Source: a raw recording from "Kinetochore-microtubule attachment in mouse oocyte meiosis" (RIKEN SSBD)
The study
The authors ask how the stability of attachments between kinetochores and microtubules is controlled during meiosis I in mouse oocytes, looking at Aurora B/C kinase, PP2A-B56 phosphatase and the stretching of bivalents (paired homologous chromosomes).

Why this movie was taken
It is one of a set of recordings of living oocytes expressing mNeonGreen-Nsl1, PP2A-B56ε-mNeonGreen or PP2A-B56ε-mNeonGreen-Nsl1, made to compare these fusions; Nsl1 is a kinetochore protein and B56ε a regulatory subunit of PP2A. Which one this oocyte had is not recorded; the file name lists only the two Nsl1 fusions. Left panel: confocal fluorescence, green the mNeonGreen fusion, magenta H2B-mCherry (chromosomes), a maximum projection of 17 planes 1.5 µm apart, so depth is lost. Right panel: transmitted light, middle plane only. 60 frames, about 15.1 min apart, 0 to 891.3 min; quick events fall between frames. Field 30 µm, 0.068 µm per pixel. The stage at the first frame and any added treatment are not recorded. Jumps of the whole field are probably the microscope re-centring. Images are smoothed, gamma 0.8, with fixed contrast per channel, so a weak channel may show mostly background; bleaching is uncorrected.

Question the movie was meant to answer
In an oocyte expressing one of these fusions, where and when is the green signal seen, and how do the chromosomes behave over time?

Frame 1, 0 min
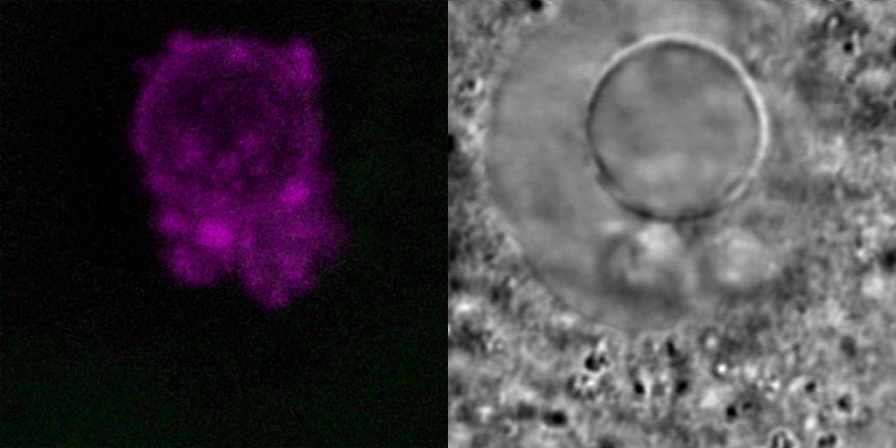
This mouse oocyte is still in prophase I arrest, with its nucleus, the germinal vesicle, intact: transmitted light shows a smooth nucleoplasm about 20 µm across, sharply set off from the granular cytoplasm. Inside lies a nucleolus about 12 µm wide, with smaller rounded bodies beside it. H2B-mCherry chromatin rims the nucleolus and clusters around these bodies, with brighter clumps that are probably heterochromatin. This resembles the "surrounded nucleolus" arrangement, which in other work marks fully grown, largely transcriptionally silent oocytes able to resume meiosis.

When the arrest is lifted, Cdk1 activation normally breaks down the nuclear envelope and chromatin condenses into 20 bivalents. A spindle then forms without centrioles, and kinetochores capture its microtubules over several hours. Aurora B/C phosphorylates kinetochore proteins and destabilises attachments; PP2A-B56 opposes it, and stretching of bivalents is thought to help tip that balance toward stability. Nsl1 belongs to the Mis12 complex, part of the microtubule-binding kinetochore core, so fusing B56ε to it should hold phosphatase there.

The mNeonGreen fusion is close to background, with at most a faint haze outside the nucleus and no kinetochore foci on the chromatin. Its protein may still be scarce, or not yet at kinetochores; this frame cannot tell which fusion is present.

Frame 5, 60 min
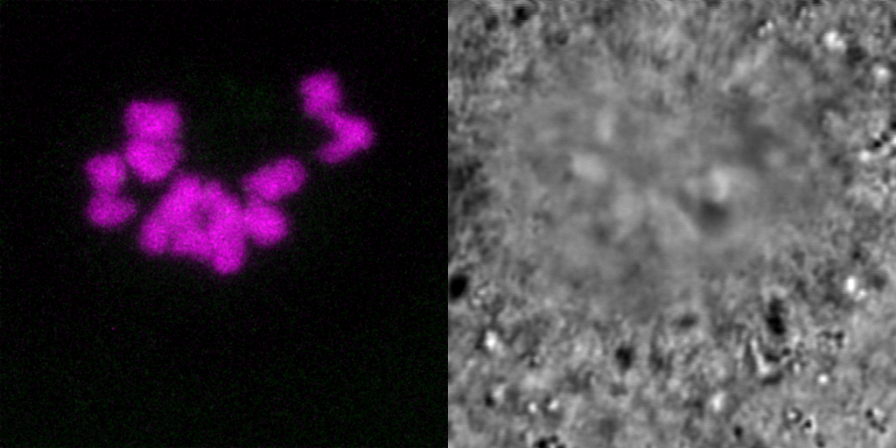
The oocyte has resumed meiosis and entered prometaphase I. Within the first 15 min the nuclear envelope broke down and the nucleolus disassembled: both outlines are lost, leaving an organelle-poor zone where the nucleus was. So at 0 min it was probably already released from arrest and close to breakdown, not stably arrested as I wrote.

Chromatin drew into a single mass by 15 min and became denser by 30 min, concentrating H2B-mCherry; condensin activity downstream of Cdk1 is the likely driver. Between 45 and 60 min the mass came apart into stubby bodies, single bivalents or small clusters, now in an arc almost 20 µm across around a chromosome-free space. In other mouse oocytes, a growing microtubule ball pushes chromosomes to its surface; that would explain the arc, but microtubules are unlabelled here.

The mNeonGreen fusion, kept out of the nucleus at 0 min, entered once the envelope opened: by 15 min a weak haze filled the former nuclear area and was strongest over the chromatin. By 60 min about three faint specks stand out on the chromosomes and none away from them, possibly the first kinetochore signal.

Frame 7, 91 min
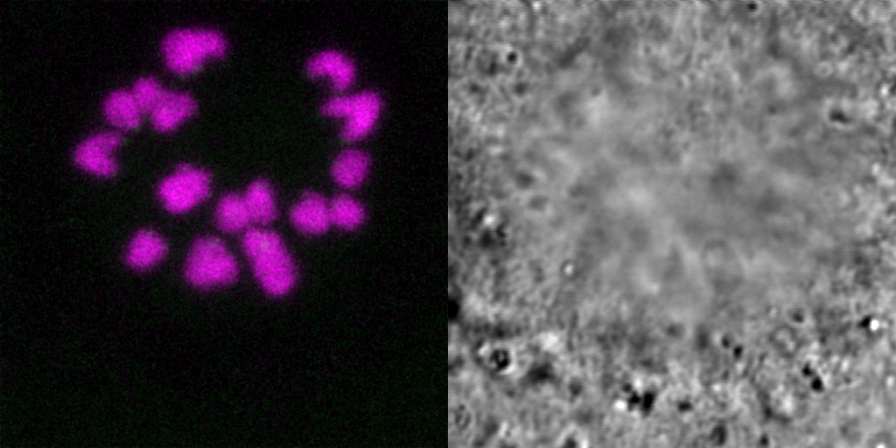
The oocyte is individualising its bivalents and spreading them around a chromosome-free centre, as expected in early prometaphase I, before alignment. The dense cluster loosened by 76 min and had clear gaps by 91 min. H2B-mCherry now resolves about 15 bodies, fewer than 20, probably because some bivalents overlap in projection. Several are crescents or V shapes, as expected when chiasmata hold compact homologues together.

The arc has become an open ring that is still about 20 µm across but is several micrometres taller. Outward pushing by a growing microtubule ball, with chromokinesins moving arms along its surface, could explain this, though rotation of the array would also alter the projection. There is no metaphase plate and no clear stretching, so stable end-on attachment to opposite poles is probably still ahead.

The mNeonGreen fusion is being recruited to small sites on the bivalents. About eleven weak foci now stand out, against about three at 60 min, many at bivalent edges facing the centre and none away from chromatin. That distribution is what kinetochores would give and random cytoplasmic specks would not. It does not show which fusion is present.

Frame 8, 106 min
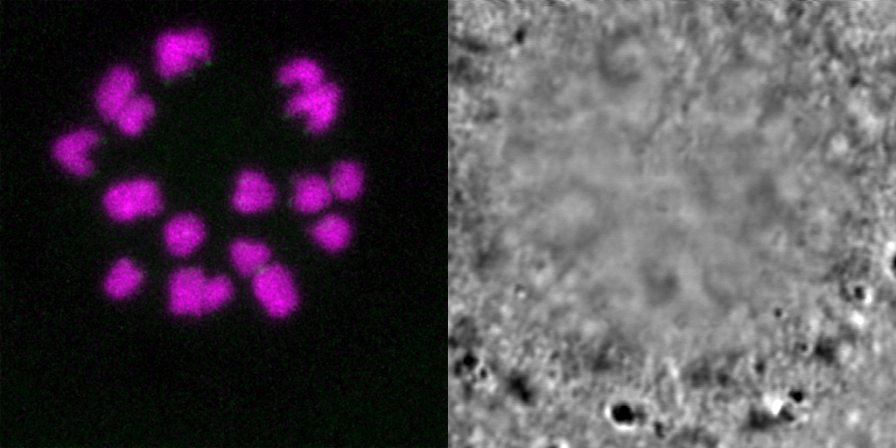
The bivalents are still rearranging in early prometaphase I while their kinetochores load more of the mNeonGreen fusion. About 17 foci now stand out on the chromosomes, up from about 11 at 91 min, and none lies away from them. They sit at inward-facing corners of bivalents, at the tips of a V-shaped one, and where two neighbours touch. Mouse centromeres lie near chromosome ends, so these are the expected kinetochore sites. Either an Nsl1 fusion or kinetochore-bound B56ε could give this pattern.

The V-shaped bivalents open toward the chromosome-free centre. In other mouse oocytes, kinetochores face the early spindle while chromokinesins push arms outward, which would explain this orientation; microtubules are unseen here.

Neighbouring bivalents have separated or regrouped, and H2B-mCherry resolves 16 or 17 bodies, but the array is still about 20 µm across. With no plate or clear stretching, attachments are probably still mostly lateral or short-lived.

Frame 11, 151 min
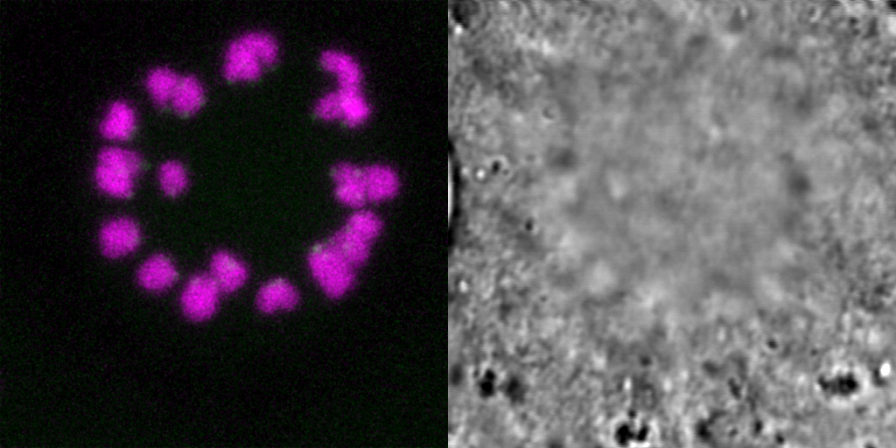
The oocyte has gathered its bivalents into a belt around a chromosome-free core about 12 µm wide. At 106 min several bivalents still overlay the middle in projection; most shifted to the edge by 136 min, and only one small body now sits inside the ring. If the stack spans the whole array, this favours a belt seen nearly end-on over a hollow shell, which would leave bivalents across the centre. In other mouse oocytes, such a prometaphase belt encircles the early spindle, with chromokinesins helping push arms outward. Tilting of the array may contribute.

The mNeonGreen fusion now marks most bivalents. About 30 foci stand out, nearly twice as many as at 106 min, mostly on inner edges and often two to a body, as expected for the kinetochores of paired homologues turned toward the spindle. Recruitment is therefore gradual, over more than two hours after envelope breakdown.

The ring remains about 20 µm across, with no plate or clear stretching, so stable bipolar attachment is probably still ahead. A diffuse mNeonGreen haze fills the core and its surroundings without resolving fibres, so it cannot be assigned to spindle microtubules.

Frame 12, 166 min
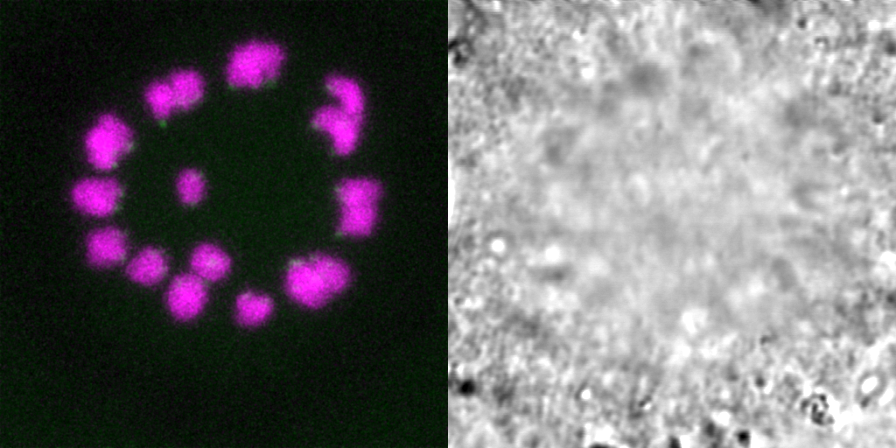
The oocyte keeps its bivalents in the prometaphase belt with their kinetochores turned toward the presumed spindle. About 35 mNeonGreen foci ring the inner face of the belt, commonly two to a bivalent, some just beyond the H2B-mCherry edge, where an outer-kinetochore protein could lie. At one side of the belt, two bodies that lay one behind the other along the radius now lie along the rim, with foci at their inner corners. The repeated placement fits kinetochores facing the spindle while arms are held outward.

The small bivalent inside the ring carries two foci, as expected for the kinetochores of its two homologues. The belt is still about 20 µm across, so local reorientation continues without plate formation or clear stretching.

The mNeonGreen haze has risen inside and outside the ring, but H2B-mCherry and transmitted light brighten in the same frame, so an optical change is likelier than new fusion protein. The pattern alone does not identify the fusion.

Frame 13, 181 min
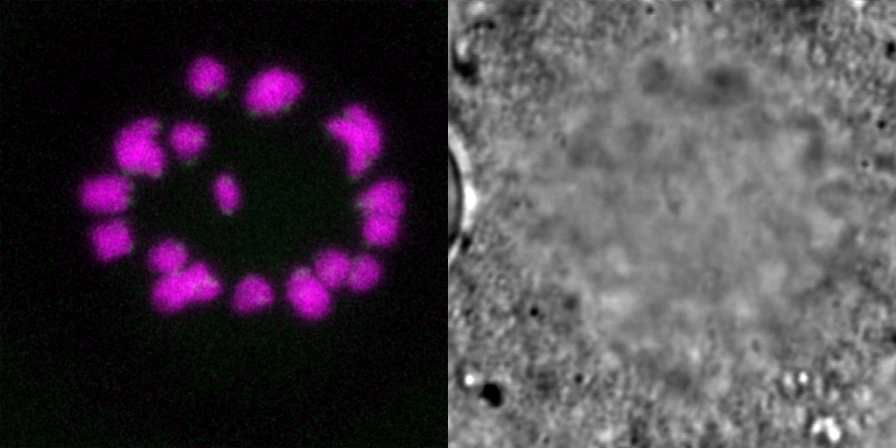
The oocyte still holds its bivalents in the prometaphase belt, but they keep shuffling along it. A large cluster has opened into about three bodies, a pair at the opposite side has come apart, and one body near there now lies inside the rim. The belt has become more oval, about 22 by 17.5 µm; tilting or lengthening of the unseen spindle could each do this.

The lone bivalent inside the ring has narrowed and lengthened from about 2.4 to 2.9 µm, with an mNeonGreen focus at each end. Kinetochores beginning to pull its homologues apart would fit, but rotation would look the same, and most neighbours remain compact.

The other bivalents still carry their foci on the inner side of the belt, about 35 in all, so kinetochore loading has levelled off since 166 min. The haze and the transmitted light have both dropped back, as expected if the brighter frame at 166 min was an optical change.

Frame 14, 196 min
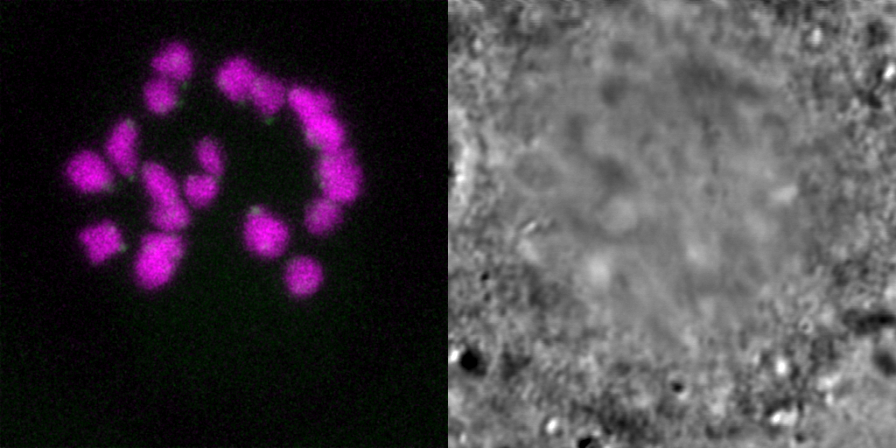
The oocyte is breaking up its even prometaphase belt. Four or five bodies now lie inside the former ring, including a touching pair and a larger bivalent that sits well in from the rim, and the rim has a wide gap on one side. The open core has shrunk from about 12 to 7-8 µm, while the array still spans about 20 by 17 µm. Bivalents could be moving inward along the unseen spindle as kinetochores gain attachments. A tilting belt would also throw its near or far side across the centre, and could explain several bodies shifting together.

About 37 mNeonGreen foci, close to the 40 kinetochore sites of 20 bivalents, lie on or just beyond the chromatin, and none away from it. Many still face inward, including those at the larger inner bivalent's tip and at a corner of a squarish bivalent at the rim. The fusion therefore marks kinetochores, although this alone does not say which fusion it is.

The small bivalent that looked stretched at 181 min cannot be followed with confidence. Neither body of the inner pair is clearly more stretched, so tension remains unsupported.

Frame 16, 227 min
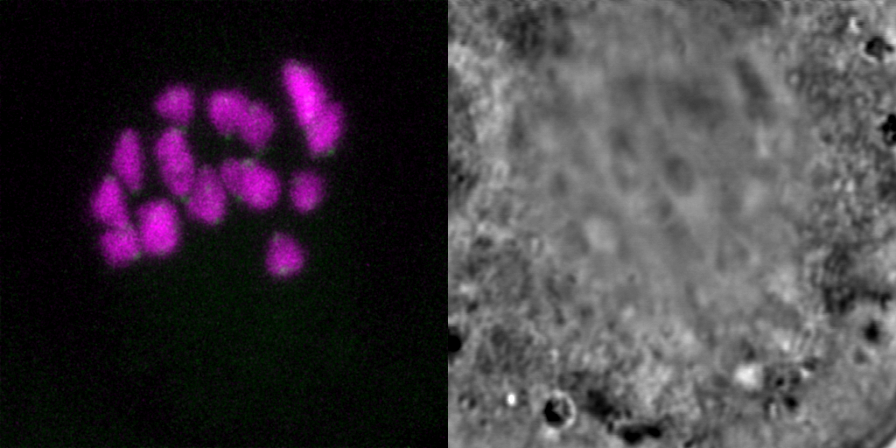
The oocyte's prometaphase belt has swung toward a side view, and some bivalents now appear bi-oriented. Its ring has closed into two rough rows about 17 µm across, with only a narrow gap between them. Most of this shift was done by 211 min, and so many bivalents moved together that tilting explains it better than separate inward migration. The unseen spindle would then run across the rows, and tension along the line of sight could have been hidden while the belt was viewed end-on.

Several bivalents now carry mNeonGreen foci at both ends, and one of them lengthened from about 3.5 to 4.5 µm between 211 and 227 min. This fits homologous kinetochores being pulled toward opposite poles, though neighbours touch its tips and tilting also exposes length. Nearby bivalents are elongated the same way, but one at the edge remains apart and compact, so alignment is incomplete.

About 40 foci stood out at 211 min, matching 20 bivalents with two homologous kinetochore sites each. A weaker mNeonGreen haze spreads from the bivalents through the organelle-poor zone where the spindle should lie.

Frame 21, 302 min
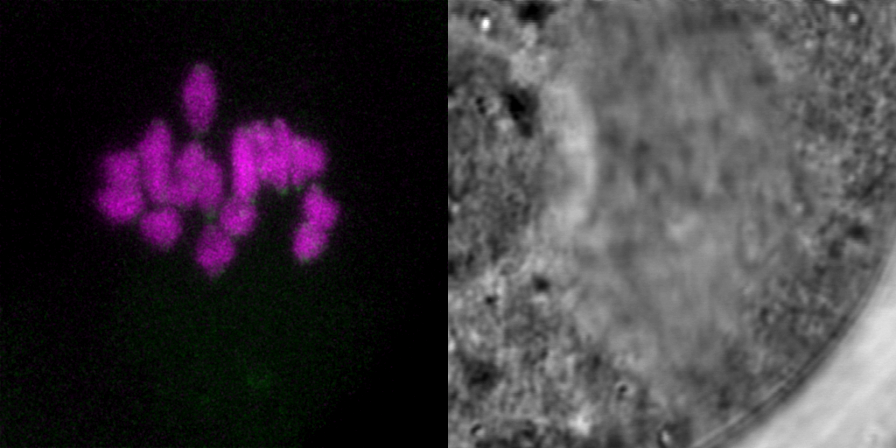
The oocyte is congressing its bivalents and bi-orienting many of them, though alignment is uneven. Through 257 min they stayed scattered over a sheet; by 302 min most lie in a band about 8 µm deep and 16 µm wide, with outliers on both sides. From 272 min, more bivalents lengthen across this band, as expected if end-on attachments are pulling homologues toward opposite poles.

mNeonGreen foci mark opposite bivalent tips, about 35 of them through 272 min, fixing them as the kinetochores of paired homologues; they dim by 302 min. One rod-like bivalent stayed about 6 µm long through 287 min, so its stretch is sustained. A lone bivalent is also elongated, with foci at both ends, despite lying outside the band: tension probably precedes full alignment.

Striations parallel to the stretched bivalents run through the organelle-poor zone at 272-287 min, probably microtubule bundles of a bipolar spindle, and mNeonGreen haze fills the same zone. A faint patch about 13 µm from the band, seen since 272 min, lies at its far end and could mark a spindle pole or a cytoplasmic aggregate. The cell margin is now several micrometres closer, perhaps through spindle migration, although oocyte rotation or a focus change could contribute.

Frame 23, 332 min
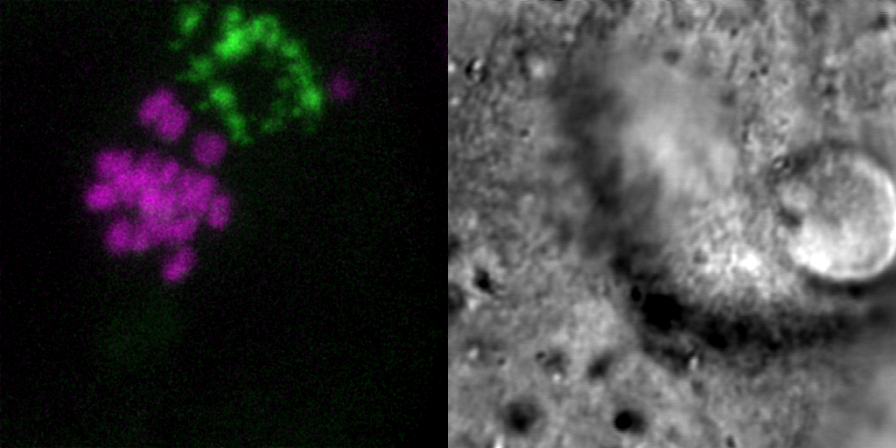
The oocyte has entered anaphase I, about 5.3 h after envelope breakdown. At 317 min its bivalents were narrow, drawn out and nearly parallel over about 14 µm, with mNeonGreen foci at several tips; more than 20 bodies can be made out, so homologues may already have begun to part. By 332 min the H2B-mCherry in view has nearly halved, from about 116 to 61 µm² of chromatin. What remains is a cluster of short, rounded bodies about 10 µm across with two or three outside it, as expected for one set of separated homologues seen along the spindle. The other set has probably left the imaged volume; a pale body beyond the mNeonGreen ring may belong to it.

The fusion has largely left the kinetochores and gathered in a clumpy ring about 9 µm wide beside the chromosomes, far brighter than any kinetochore. This is probably the spindle midzone, seen obliquely: a sister oocyte of this set shows similar bright bars between two separating chromosome sets. In other cells PP2A-B56 acts with KIF4A at the anaphase central spindle (PMC7108865). That favours a fusion containing B56ε, since two sister oocytes with bright kinetochores divided without such a ring.

A dark boundary now cuts into the cytoplasm, probably the furrow of the first polar body.

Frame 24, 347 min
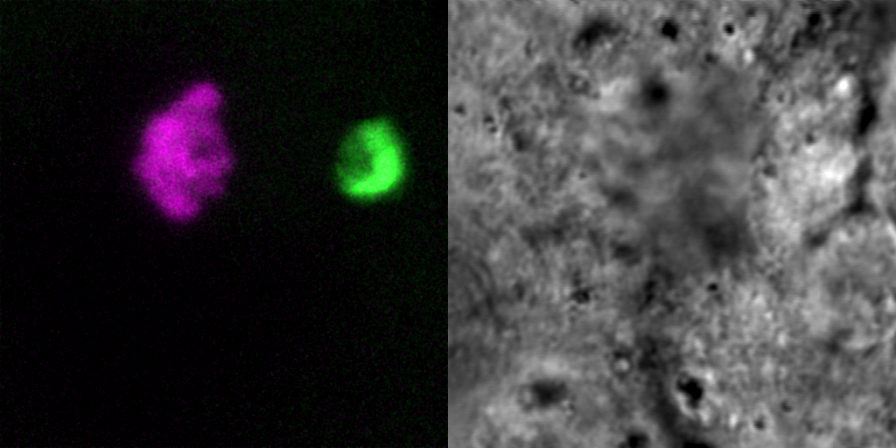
The oocyte is finishing meiosis I and probably cutting off its first polar body. The chromosome set in view has drawn together into one lumpy mass about 6.5 by 9.5 µm, and its H2B-mCherry stays near half the 317 min level, so the homologues have not rejoined. Chromosomes of another oocyte of this set clump in the same way just after anaphase I, so this compaction is expected and need not mean cell death.

The mNeonGreen ring has contracted in one interval from about 9 µm to a compact shell about 5 µm across, some 12 µm from the chromatin. This is how a spindle midzone would look as the cleavage furrow squeezes it into a midbody. Dark crevices beside the spindle region divide the cytoplasm into rounded lobes, probably the oocyte and the emerging polar body. The sister chromosome set is not in view, so its position is inferred.

No clear fusion foci mark the compacted chromosomes. Kinetochore binding has therefore fallen sharply since metaphase while the fusion is concentrated at the midzone.

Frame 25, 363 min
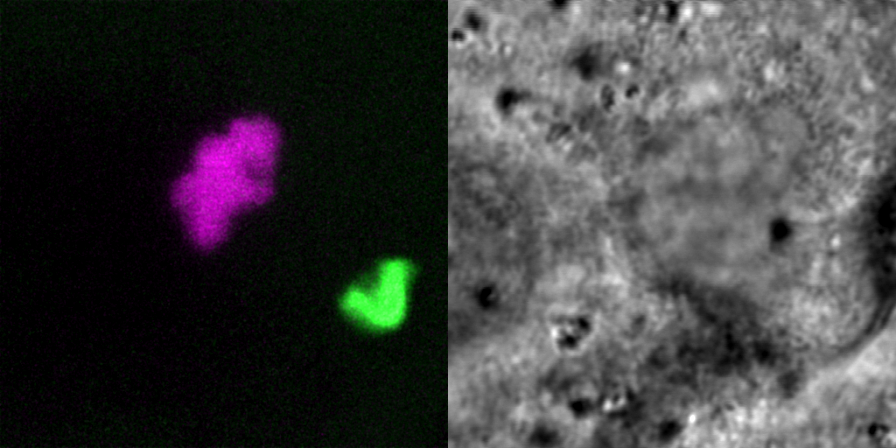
The oocyte keeps its chromosomes in one clump, about 10 µm long and 5-6 µm across, as it passes from meiosis I toward meiosis II. H2B-mCherry looks slightly more even but stays condensed, and no nuclear outline forms around it. In oocytes the second meiotic division follows the first directly, without an intervening S phase (PMC7072534), so the chromosomes are expected to remain packed.

Transmitted light shows an organelle-poor zone about 11 µm wide around and beside much of the clump. It probably holds the remains of the anaphase spindle or the start of the next one, since spindles exclude organelles, but no microtubules are labelled.

The bright mNeonGreen shell has opened into a V and stays about 12-13 µm from the chromatin, next to a dark crevice in the cytoplasm. It is probably the midbody in the bridge to the polar body. It and the chromatin have swung the same way, suggesting that the cell or its contents partly rotated. There are no clear kinetochore foci on the clump, so most of the fusion bound to any structure is still at the midbody.

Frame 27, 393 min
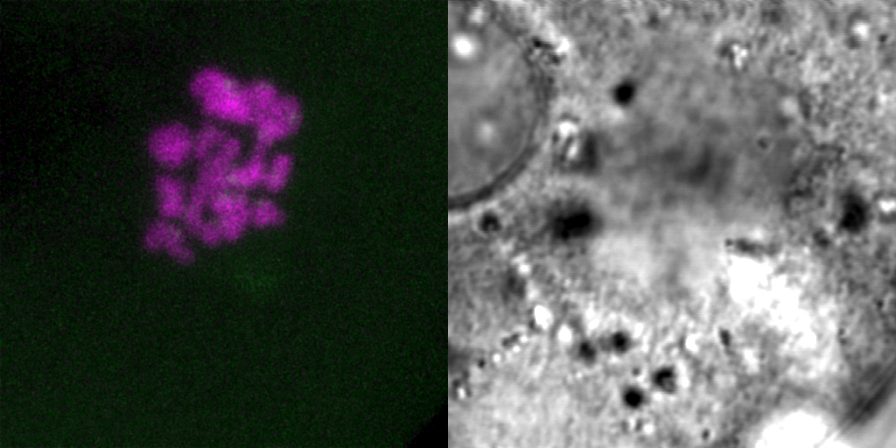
The oocyte is entering meiosis II: the chromosomes packed together after anaphase I are separating into individual bodies. The mass had broadened slightly by 378 min, and by 393 min H2B-mCherry resolves about 15 short, rounded bodies over roughly 10 by 13 µm, in a patch of organelle-poor cytoplasm. They went from clump to separate chromosomes with no nucleus or decondensed stage in view, as expected for the direct passage into prometaphase II. They should now be homologues that have parted, each still two sister chromatids joined at the centromere.

The mNeonGreen midbody had dimmed by 378 min and is at most a trace by 393 min. It has either dispersed after the furrow closed or left the imaged depth. At the same time about seven foci return on the chromosomes, so the fusion is probably moving back to kinetochores or centromeres.

The smooth, sharply bounded body in the cytoplasm is not new: it lay beside the spindle before anaphase, so it is not the polar body. It is probably a vacuole or an injected oil droplet, since the other oocytes of this set hold similar spheres.

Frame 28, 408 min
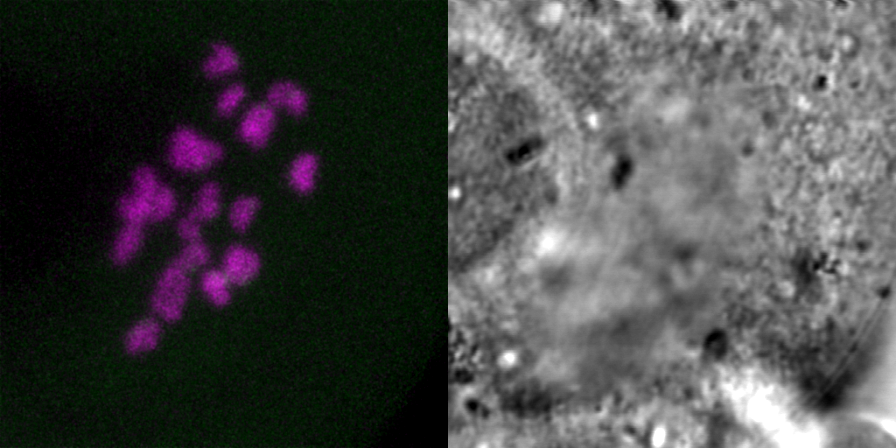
The oocyte is in prometaphase II, with its chromosomes spread over a wide area before they align. The array has grown in one interval from about 10 by 13 µm to about 21 by 11 µm, with wide gaps between bodies. A second spindle assembling around chromosomes that have not yet gained stable attachments would scatter them this way, though rotation may add to the change.

H2B-mCherry resolves 16 or 17 compact bodies, probably most of the 20 chromosomes, with some overlapping. They are smaller than the bivalents before anaphase, typically about 2.7 by 1.9 µm against 3.3 by 2.4 µm at 302 min, as expected once homologues have separated and each chromosome is a pair of sister chromatids. Some are bent or V-shaped, which fits sister arms held together at one end.

The organelle-poor zone has enlarged around them, so the chromosomes probably share a growing spindle region.

Only about six weak mNeonGreen foci stand out on the chromosomes, against more than 30 at 272 min. Kinetochore or centromere binding is therefore still low soon after meiosis I. The rounded body nearby excludes the fusion.

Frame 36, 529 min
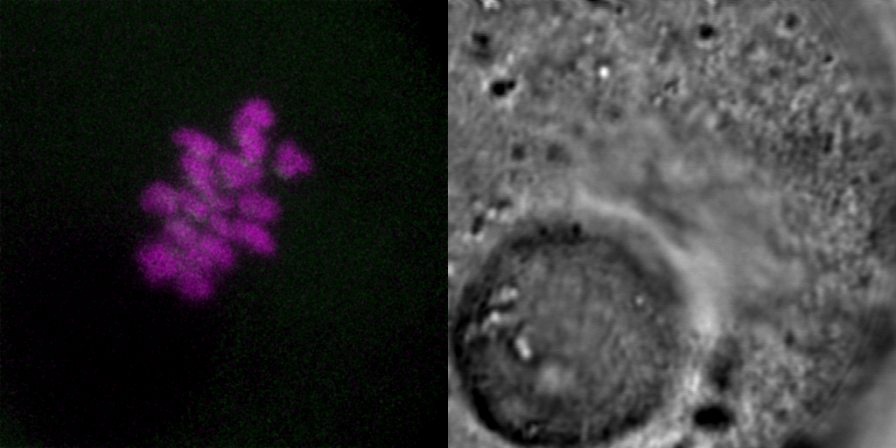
The oocyte has assembled a metaphase II plate from its scattered chromosomes. They spread furthest at 423 min, in two loose rows plus outliers. They regathered by 453 min into one band with many elongated side by side across it, and by 468 min into a plate about 14 by 6 µm. This fits sister kinetochores gaining attachments to opposite poles. The rows rejoined, so they were not anaphase II.

An organelle-poor, faintly striated zone crosses the plate at about a right angle from 453 to 468 min, a sign of a bipolar second spindle. From widest scatter to plate took about 45 min, much quicker than congression in meiosis I. In other mouse oocytes the meiosis II spindle likewise becomes bipolar far faster than the first (PMC7253481).

One or two chromosomes stray from the plate after 468 min, and it has broadened to about 9 µm, through tilting or loosening. The smooth body, about 15 µm across, borders the curved clear zone and may press on the spindle. About ten mNeonGreen patches are visible at 529 min, mostly near the middle of the chromosome array, as expected if the fusion is returning to sister centromeres.

